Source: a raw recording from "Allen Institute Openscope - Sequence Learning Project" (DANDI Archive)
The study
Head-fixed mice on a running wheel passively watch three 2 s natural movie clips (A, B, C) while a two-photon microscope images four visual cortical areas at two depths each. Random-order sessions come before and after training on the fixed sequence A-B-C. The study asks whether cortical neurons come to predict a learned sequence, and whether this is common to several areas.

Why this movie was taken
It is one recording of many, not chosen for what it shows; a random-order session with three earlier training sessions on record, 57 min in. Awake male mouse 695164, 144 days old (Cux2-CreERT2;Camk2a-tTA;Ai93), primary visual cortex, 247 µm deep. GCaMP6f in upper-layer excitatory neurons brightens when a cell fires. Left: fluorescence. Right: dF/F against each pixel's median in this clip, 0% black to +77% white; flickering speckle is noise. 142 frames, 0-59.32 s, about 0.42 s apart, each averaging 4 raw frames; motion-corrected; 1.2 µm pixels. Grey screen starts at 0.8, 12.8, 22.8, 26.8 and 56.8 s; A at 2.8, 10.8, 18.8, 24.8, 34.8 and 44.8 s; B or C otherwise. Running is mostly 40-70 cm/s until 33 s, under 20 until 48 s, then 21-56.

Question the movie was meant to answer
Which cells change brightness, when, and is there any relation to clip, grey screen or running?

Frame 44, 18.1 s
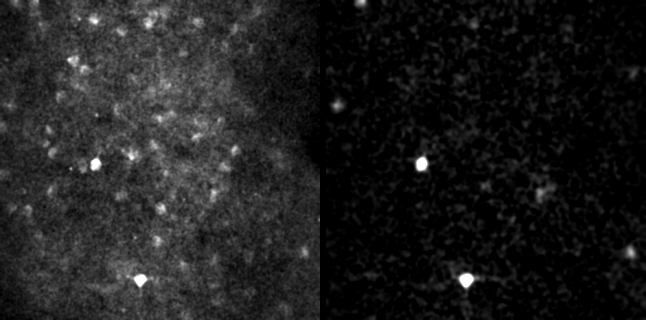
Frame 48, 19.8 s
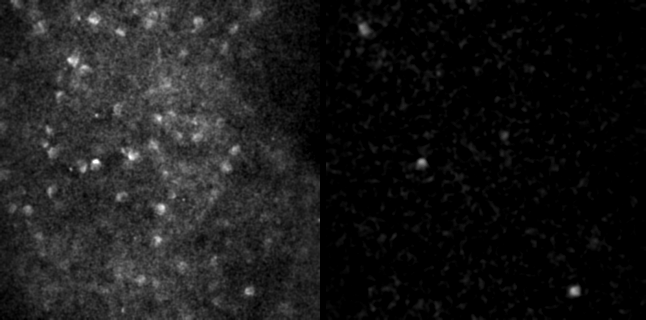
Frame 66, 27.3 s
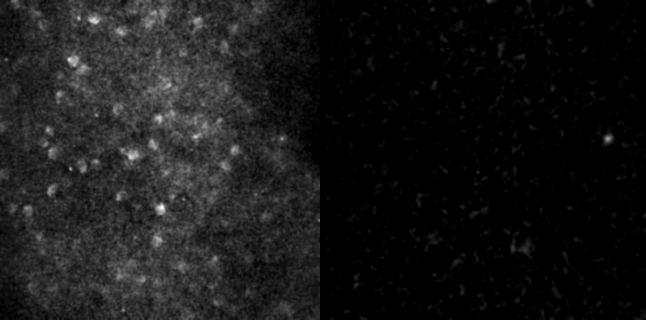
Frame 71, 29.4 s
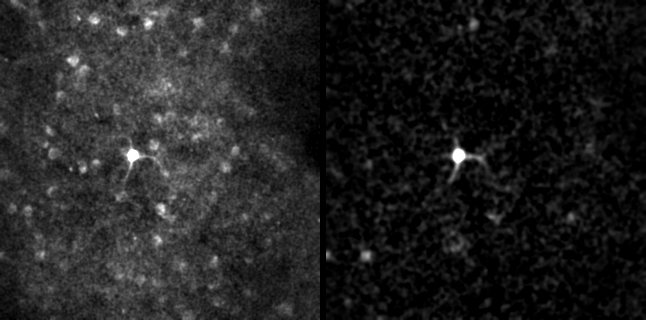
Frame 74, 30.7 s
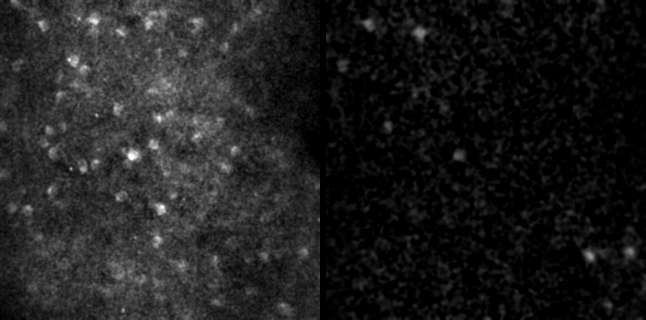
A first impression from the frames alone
C neuron fires at the end of C whatever follows, and fires again 1.7 s into grey. The cell is strong at the end of C when the next item is C, A, grey or B (16.8, 18.9, 22.7, 32.8, 48.8, 54.7 and 56.8 s). The item order implied by my notes has ten completed C showings, so this is seven of ten, not the seven of nine in my summary. At 56.8-57.2 s it stays saturated into grey, dims by 58.1 s and rebounds at 58.5 s, which needs fresh spikes without a movie. Drive by C's last features, a true offset response, and internally sustained activity after C all remain open. In a sequence-learning study, a cell marking the end of the last trained element is worth separating from a feature detector.

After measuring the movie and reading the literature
A neuron fires as movie clip C ends
One mouse visual-cortex neuron lit up strongly around the end of one movie clip in 7 of 10 showings whatever came next, but it also fired earlier in that clip in 4 of 10 and fired again well into a blank screen in only 1 of 2 chances, so an ordinary preference for moments of the movie is more likely than a learned end-of-sequence signal.

A layer 2/3 neuron in V1 brightens strongly around the end of clip C in 7 of 10 completed showings (dF/F 0.46-0.96) and stays near baseline at 14 of 14 ends of A or B. It does so at least once with each follower: C, A, B and grey. The first reader's count holds. Three showings give only 0.15-0.19.

The tests that would settle the cause could not be run: unaveraged timing of the burst, a frozen or shortened C, eye position, and the cell before training. What follows on cause is inference.

The reader left out that the cell also bursts about 1.2 s into C in 4 of 10 showings. A pure end marker would not do this; a cell that likes particular moments of a movie would. Sparse, timed episodes with variable gain are established in V1 (PMC8397750).

A second cell in the field peaks only at C's end, in 7 of 10 showings and 0 of 19 other items. In two other movies, cells peak around the end of A or B in 9 of 9, 7 of 7 and 5 of 5 showings. Firing around a clip's end is thus not reserved for the last trained clip. No C-end cell appeared in four other random-order movies. In the training movie the cell's position is silent, with the mouse still.

An offset response remains possible. Averaging four raw frames into 0.42 s, with an unknown label convention, leaves onset between 1.60 and 2.16 s after C starts. The early burst favours features for the target; for the second cell nothing does. Misses are not shared between the two cells and the link to running depends on the window (p 0.043 or 0.090), so no running claim is made.

The grey rebound is a real measurement: 0.54 three frames after the peak, when four other bursts are at or below 0.09. But it occurred in 1 of 2 C-to-grey changes, and in 0 of 24 chances for six C cells of the shallower plane. It is one event, not a property. Timed grey activity after sequences is already described and largely unchanged by training (PMC10849505).

Processing: display clipping cannot create bursts but hides their true size; averaging blurs onset; the dF/F median was avoided by measuring the left panel; nearby regions do not follow. A one-minute excerpt of a 70-minute session gives only ten Cs and two C-to-grey changes, so a chance grey burst cannot be excluded. The record gives no results and no paper was found.

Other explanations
1. Offset response to the end or cut of C (about 20%). For: strong with every follower type; onset up to 2.16 s allowed; the second cell has nothing before C+1.8 s. Against: the target's 1.2 s burst; under bin-centre labels the onset precedes the cut. Not excluded, and for the second cell it is as good as features.
2. Learned marker of the sequence's end (about 3%). For: C is the last trained clip; 2 C-end cells here. Against: random order; A-end and B-end cells exist; silent in the training movie, though the mouse was still. The needed test, the cell before training, is not available.
3. Activity sustained internally in grey (about 10% as cause of the 58.5 s event, separate from the shares above). For: no decay in that case. Against: 1 of 2 here; second C-end cell at most 0.15 in the same grey; 0 of 24 in rec_16015586. A spontaneous burst or eye movement is simpler, but untested.
4. Motion, bleed-through or display artefact (about 2%). Nearby regions do not follow; the other depth has maximum 0.35 and C-end mean 0.13 at this position.

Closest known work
Nearest: PMC8397750 (opened, passages). Same: mouse V1 layer 2/3 excitatory cells fire in sparse episodes precise in time within a repeated movie clip, several per cell, with gain that changes separately per episode. Differs: gain changes mainly across weeks; no random followers; clip ends not singled out in the passages read. Left as new: only that one episode sits at a clip end with all four follower types, and one unexplained grey event.
PMC10849505 (opened, passages): grating sequences in V1 layer 2/3; a subpopulation active about 300 ms into grey after the sequence and another ramping later, largely unchanged by training. Same: timed activity in grey after a sequence. Differs: gratings, 250 ms elements, populations.
PMC8967903 (opened, passages): running changes V1 responses, with positive and negative cells. Population statistics only.
PMC13585280 (opened for offset terms): nothing relevant returned.
PMC10619982 (abstract only; not opened): movie-selective firing in particular segments.

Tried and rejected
Motion or neuropil and bleed-through from the other plane: rejected for this cell. The B-end responses at x 94-95, y 33 in both planes of this mouse may be one cell or bleed-through and are not counted as independent. Onset fit across the boundary: not decisive. Running gain: depends on the window chosen and misses are not shared with the second cell; dropped as a claim. The B-end cell in the main movie weakens with time (rho -0.88, p 0.004) rather than clearly with running (p 0.12). First per-cell screen was too liberal in rec_16015508; replaced by ring-subtracted screen and a window-corrected test of nine hits; the nine were chosen from the same data, so the weak ones (rec_16015508 A; x 241, y 205 in rec_16015350) are leads only. My first draft said the second cell fired in 8 of 10; the count is 7 of 10.

